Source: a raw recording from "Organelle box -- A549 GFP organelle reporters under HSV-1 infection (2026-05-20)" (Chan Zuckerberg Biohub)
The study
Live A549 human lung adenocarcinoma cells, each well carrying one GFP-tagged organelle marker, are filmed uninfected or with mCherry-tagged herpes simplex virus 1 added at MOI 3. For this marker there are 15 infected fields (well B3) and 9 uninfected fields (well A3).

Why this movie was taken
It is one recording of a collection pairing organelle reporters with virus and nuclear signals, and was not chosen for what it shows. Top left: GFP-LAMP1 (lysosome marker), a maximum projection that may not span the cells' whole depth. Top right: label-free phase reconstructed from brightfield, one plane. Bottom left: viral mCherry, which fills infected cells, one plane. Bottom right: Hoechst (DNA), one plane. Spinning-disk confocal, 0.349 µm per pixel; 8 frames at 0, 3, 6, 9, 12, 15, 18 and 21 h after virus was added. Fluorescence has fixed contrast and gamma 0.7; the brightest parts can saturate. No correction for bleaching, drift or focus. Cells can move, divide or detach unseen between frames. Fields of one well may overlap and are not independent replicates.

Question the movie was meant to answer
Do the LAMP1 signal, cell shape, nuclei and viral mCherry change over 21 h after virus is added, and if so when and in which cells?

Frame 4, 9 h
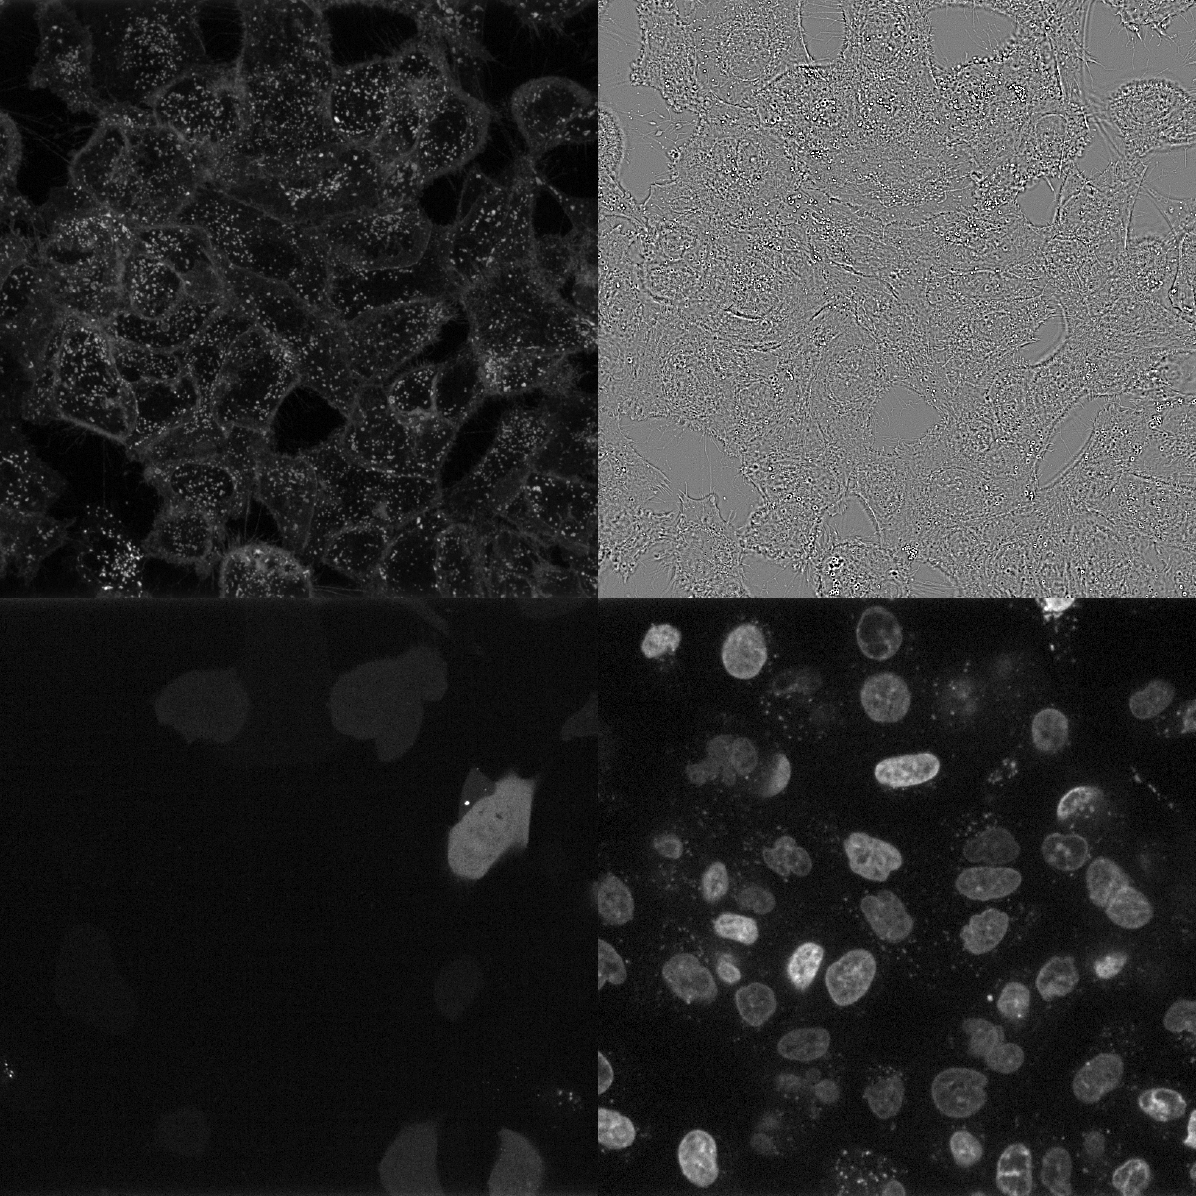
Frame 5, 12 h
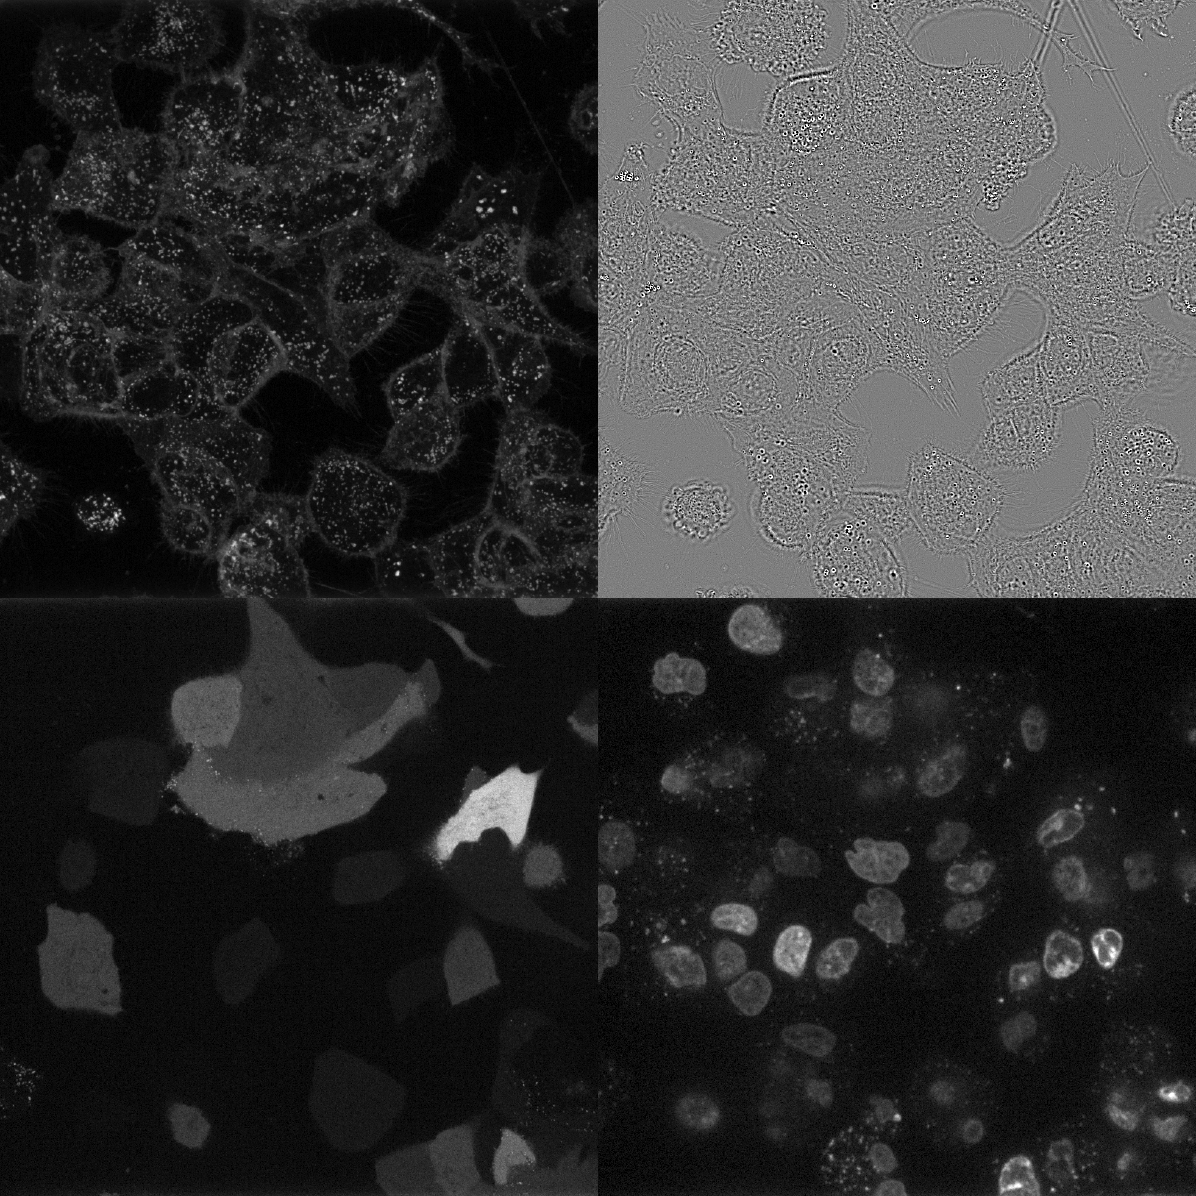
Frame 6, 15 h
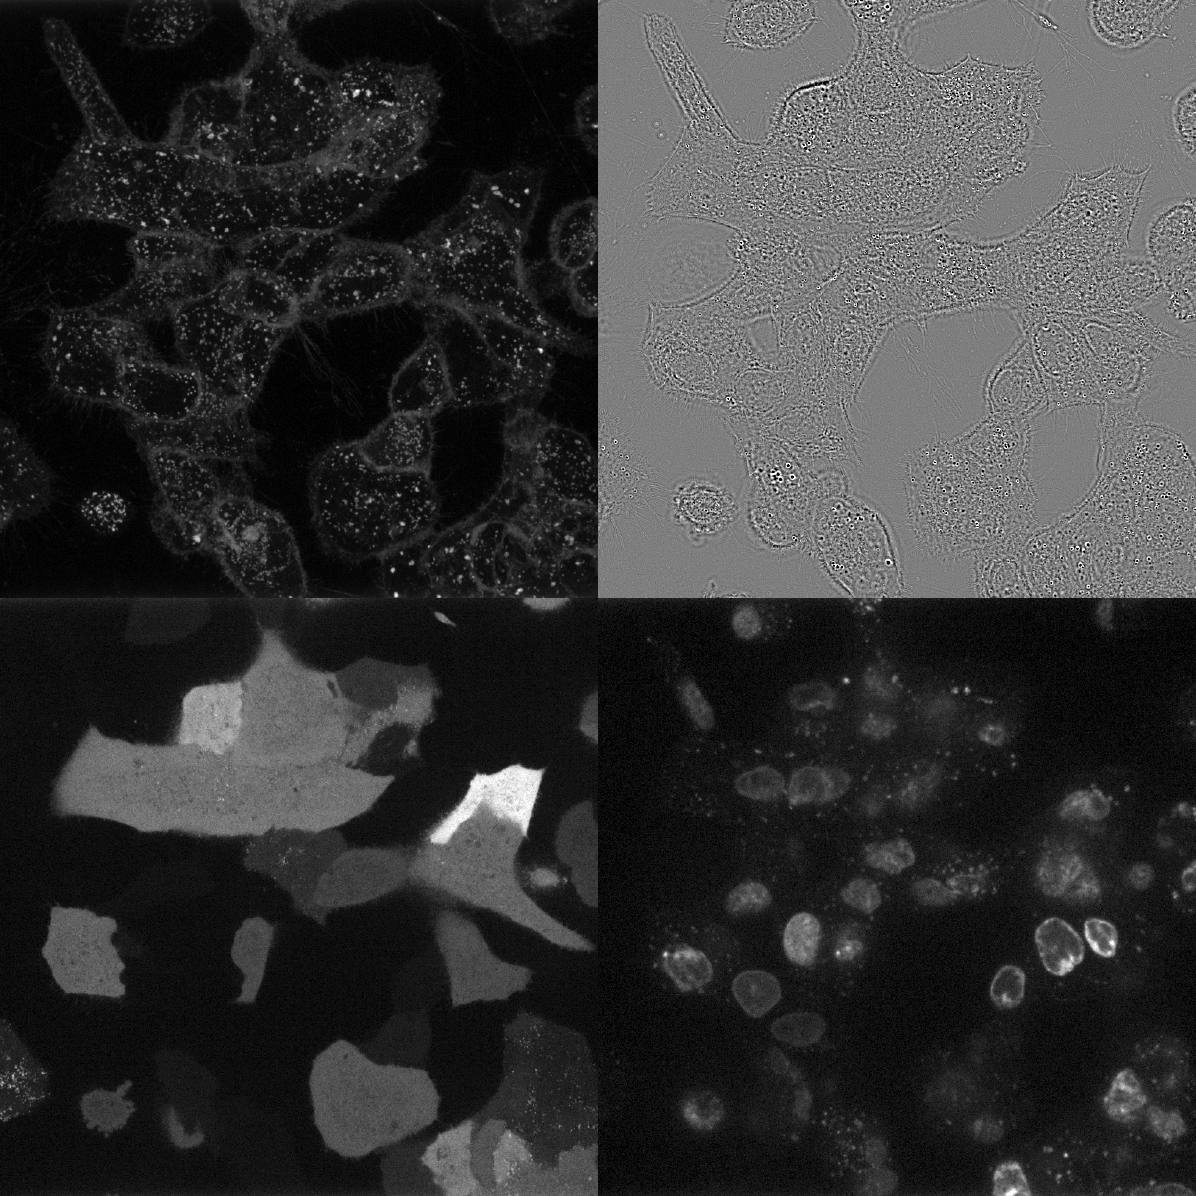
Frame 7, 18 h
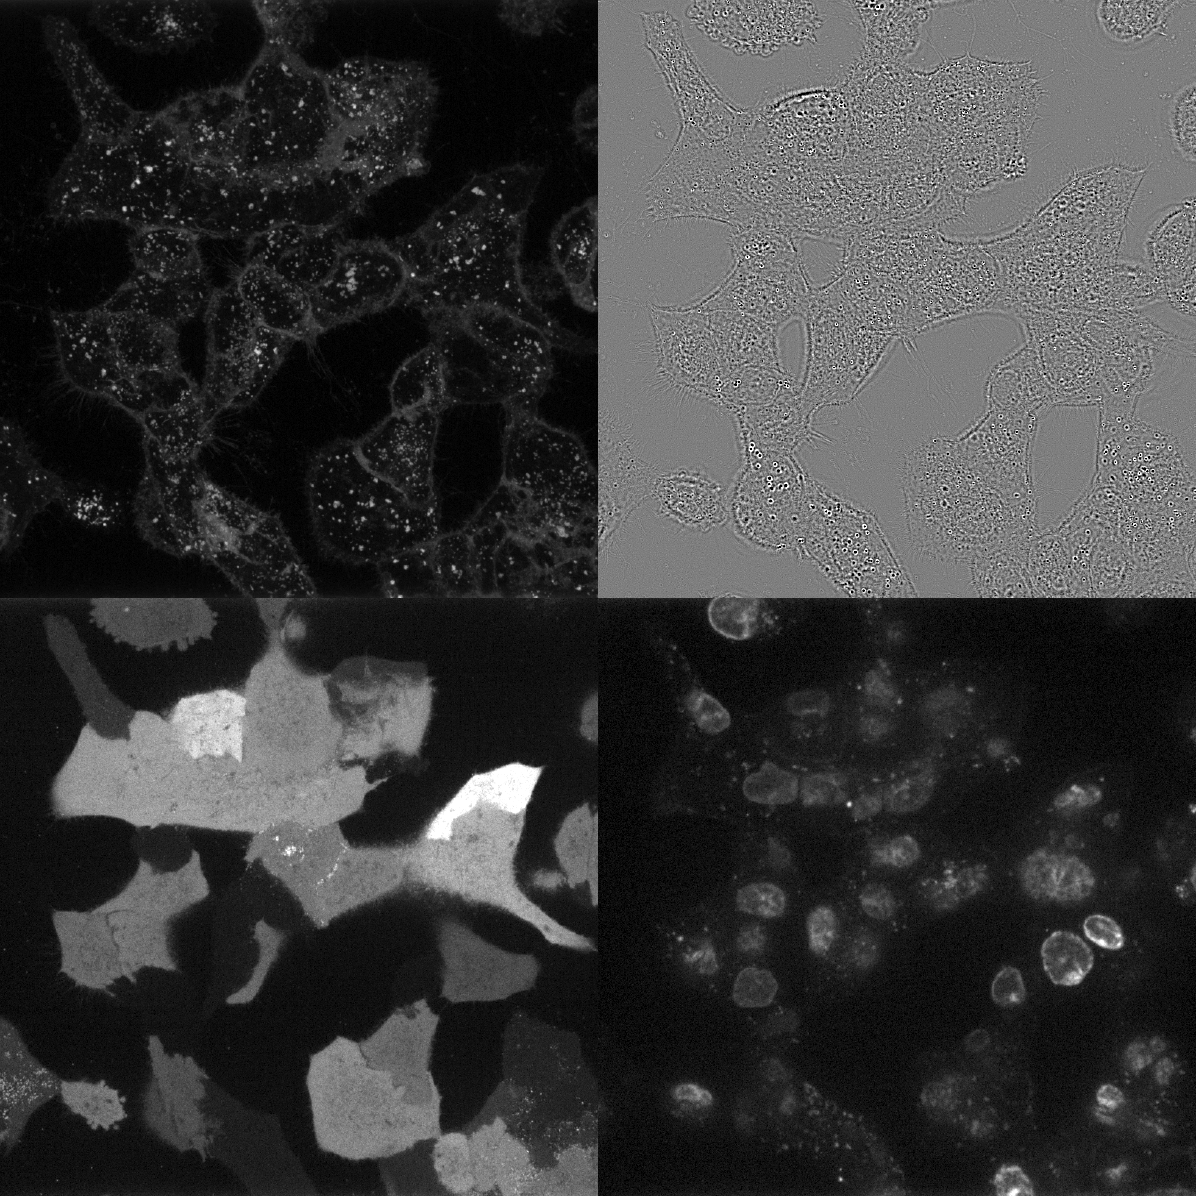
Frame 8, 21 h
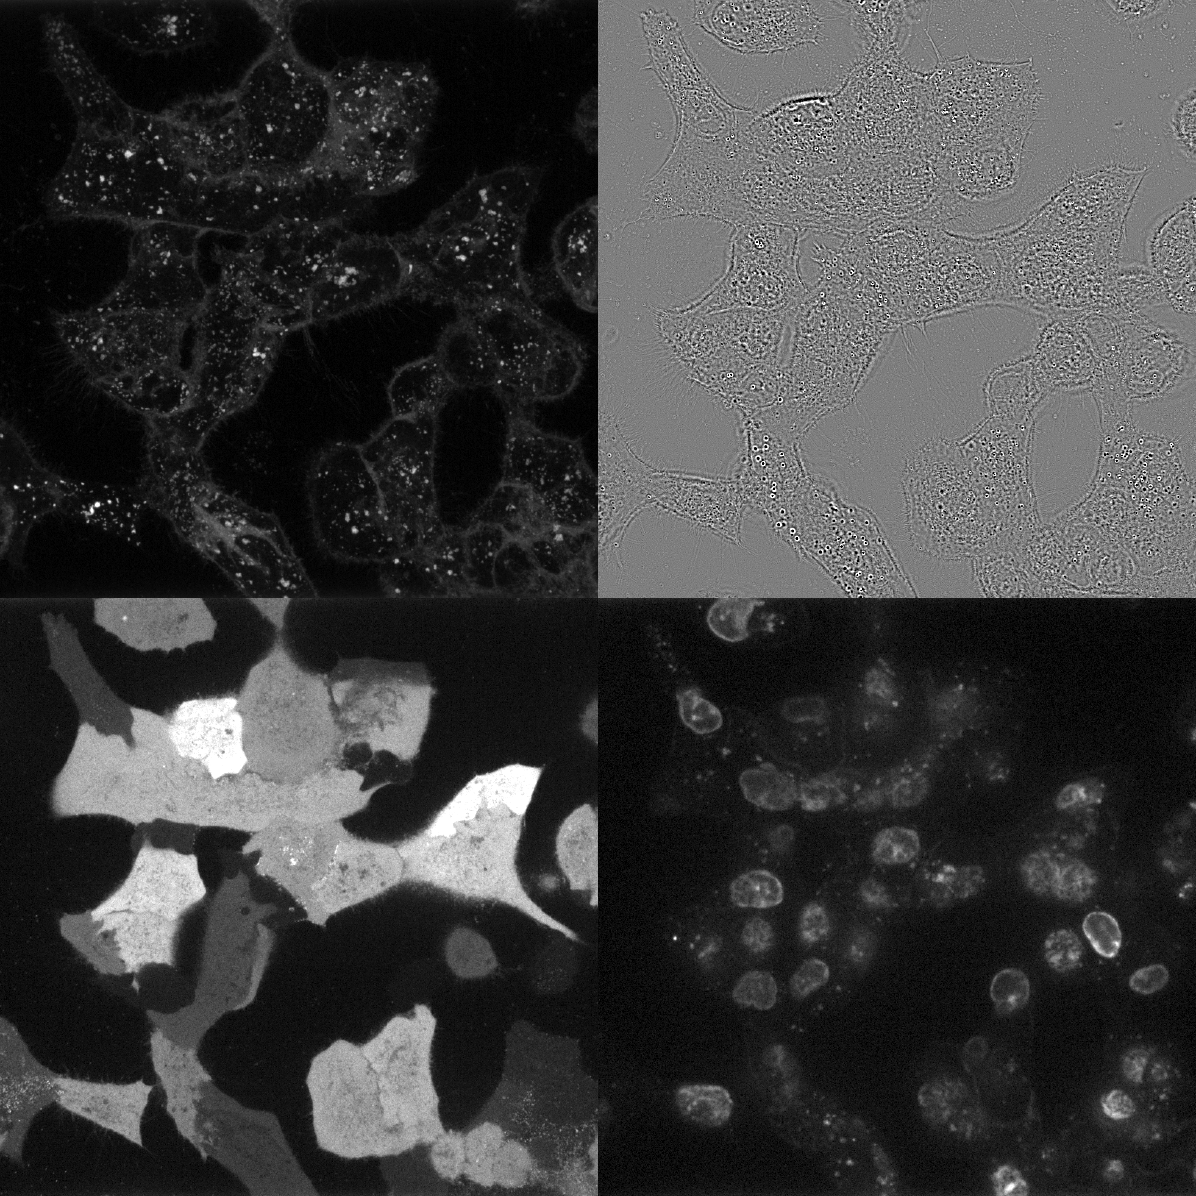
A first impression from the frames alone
MCherry specks outside an infected cell's edge lie where the neighbour later holds a cluster of mCherry puncta. Seen: at 12 h granular mCherry specks fringe the lower and left edge of the broad positive cell, over territory with almost no diffuse mCherry. By 18 h a central cell occupies the place below that edge and carries bright puncta at nearly the same position, persisting at 21 h. Inference: the infected cell may leave reporter-filled membrane fragments, footprints or virus-rich material that the neighbour captures, before or as its own diffuse mCherry rises. This links the fringe to puncta the notes treated as possible local aggregates. With 3 h gaps, the specks cannot be shown to be the same objects.

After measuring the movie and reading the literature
Red specks beside infected cell precede neighbour's puncta
Neighbours with red specks over their nuclei, next to a herpes-infected cell, all showed red puncta 3 h later (4 of 4, against 4 of 31 neighbours without such specks), but the movies do not show whether material was passed on or the neighbour made it.

First, what is missing. Transfer needs four tests: tracking a speck across the gap, its height, its donor origin, and blocked uptake. Tracking was tried and failed from 12 to 15 h, though the test is weak because 15 to 18 h fails too. The others cannot be run on these data.

What is seen. At 12 h the broad infected cell has a ragged lower and left margin with granular mCherry specks. The site was at background at 9 h. The neighbour beneath has no diffuse mCherry above background. By 15 h, earlier than the first reader said, it is diffusely positive and carries puncta within a few micrometres of the specks; they are brightest at 18 h and remain at 21 h. The neighbour was there all along: 24 of 29 detected specks lie within its nuclear outline at 12 h.

Does it repeat? I followed mCherry-negative nuclei in contact with infected cells for 3 h in four infected fields. Of those with at least two specks, 4 of 4 later had puncta; of the rest, 4 of 31. The direction held in all 12 settings among nuclei that turned positive, with p from 0.001 to 0.05. The four are the named cell, two nuclei at one site in B_3_7, and one weak example in B_3_8 with dim dots away from a fringe. They share a well, and the test was designed after seeing the data. Two uninfected fields have no bright specks from 9 h on.

What speaks against transfer. Only 67 of 469 bright spots in newly positive ground had an earlier outside speck within 15 px. The named cluster's summed signal is equal at 12 and 15 h, then rises 6.5-fold by 18 h, against 1.55-fold for the donor. Self-made accumulation is not a clean fit either: the neighbour's diffuse signal rises 3.8-fold, and the cluster falls at 21 h while diffuse signal still rises. Focus and saturation limit both arguments. The main-field spot enrichment comes mostly from other places, 23 of 25 spots.

Imaging limits. mCherry is a single plane, so projection did not create the specks, but a thin donor edge above or below the neighbour would look the same. GFP is a projection and cannot give height. Gamma, clipping and 3 h gaps prevent identity or strict photometry.

Reading. Material from the donor edge lying on or in the neighbour leads slightly (about 45%) over the neighbour's own accumulations (about 40%). Cause and uptake are untested. No paper accompanies the record. Nearest is PMC10002666, where an HSV-1 particle bolus passes to a neighbour that later shows replication; at most this is an A549 example of that kind.

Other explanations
1. The neighbour's own mCherry accumulations, with the fringe a coincident ragged donor edge: about 40%. For: 402 of 469 spots have no earlier speck nearby; 4 of 31 speck-poor contact nuclei and 5 of 46 distant ones still gained puncta; bright nuclear dots grow in B_3_8 at 21 h without a fringe over them. Against: the 4/4 versus 4/31 association; the cluster sum rises 6.5-fold to 18 h against 3.8-fold for the neighbour's diffuse signal, then falls to 19648 at 21 h while that diffuse signal keeps rising. 2. Donor edge or ruffle persistently overlapping the neighbour in this one plane, with no transfer: about 10%. For: specks adjoin the donor edge. Against: puncta at 15 h are detached from that straightened edge. 3. Artefact, autofluorescence or bleed-through, or early foci inside the neighbour: about 5%. Against artefact: uninfected fields; high-pass correlation inside the nuclear outline at 12 h 0.06 with GFP and -0.08 with Hoechst. For early foci: a nucleus near (570,500) in the main field has bright dots at 9 h before diffuse signal.

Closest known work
Nearest: PMC10002666 (opened; preprint). HSV-1 particles gather at cell edges and contacts; text for Figure 9B reports a bolus passing to an uninfected cell at about 14 hpi, with nuclear mRFP-VP26 about 4 h later. Same: edge clusters, then infection in the neighbour. Differs: tagged capsids, direct transfer seen in fast imaging, in an experiment described in Vero cells. PMC5142513 (opened): HSV-encoded eGFP passes through nanotubes to uninfected mesothelioma cells. PMC5923088 (opened): isolated HSV-1 microvesicles are endocytosed and infect. PMC12510583 (opened): review, HSV-2-induced migrasomes infect HaCaT and CHO cells. Left as new: only a possible A549 example with a cell-filling reporter, at 3 h spacing.

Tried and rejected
Pattern matching 12-15 h fails; 15-18 h fails too and 18-21 h barely passes, so it cannot decide identity. Spot-level enrichment in the main field (83% against 17%; 25/52 against 10.5% of area) is not evidence for the named site: it supplies only 2 of those 25 spots, the other 23 lie in two other speckled regions. Small clusters elsewhere matched in 0 to 0.67 of specks. My first draft said the link did not clearly repeat; the nucleus-level count went against that and I changed the ranking. The first integrated signal at 12 h (20794) included the donor edge and was replaced. A check returned nothing. Cannot be run here: donor-colour labelling, uptake block, mCherry height, imaging faster than 3 h.

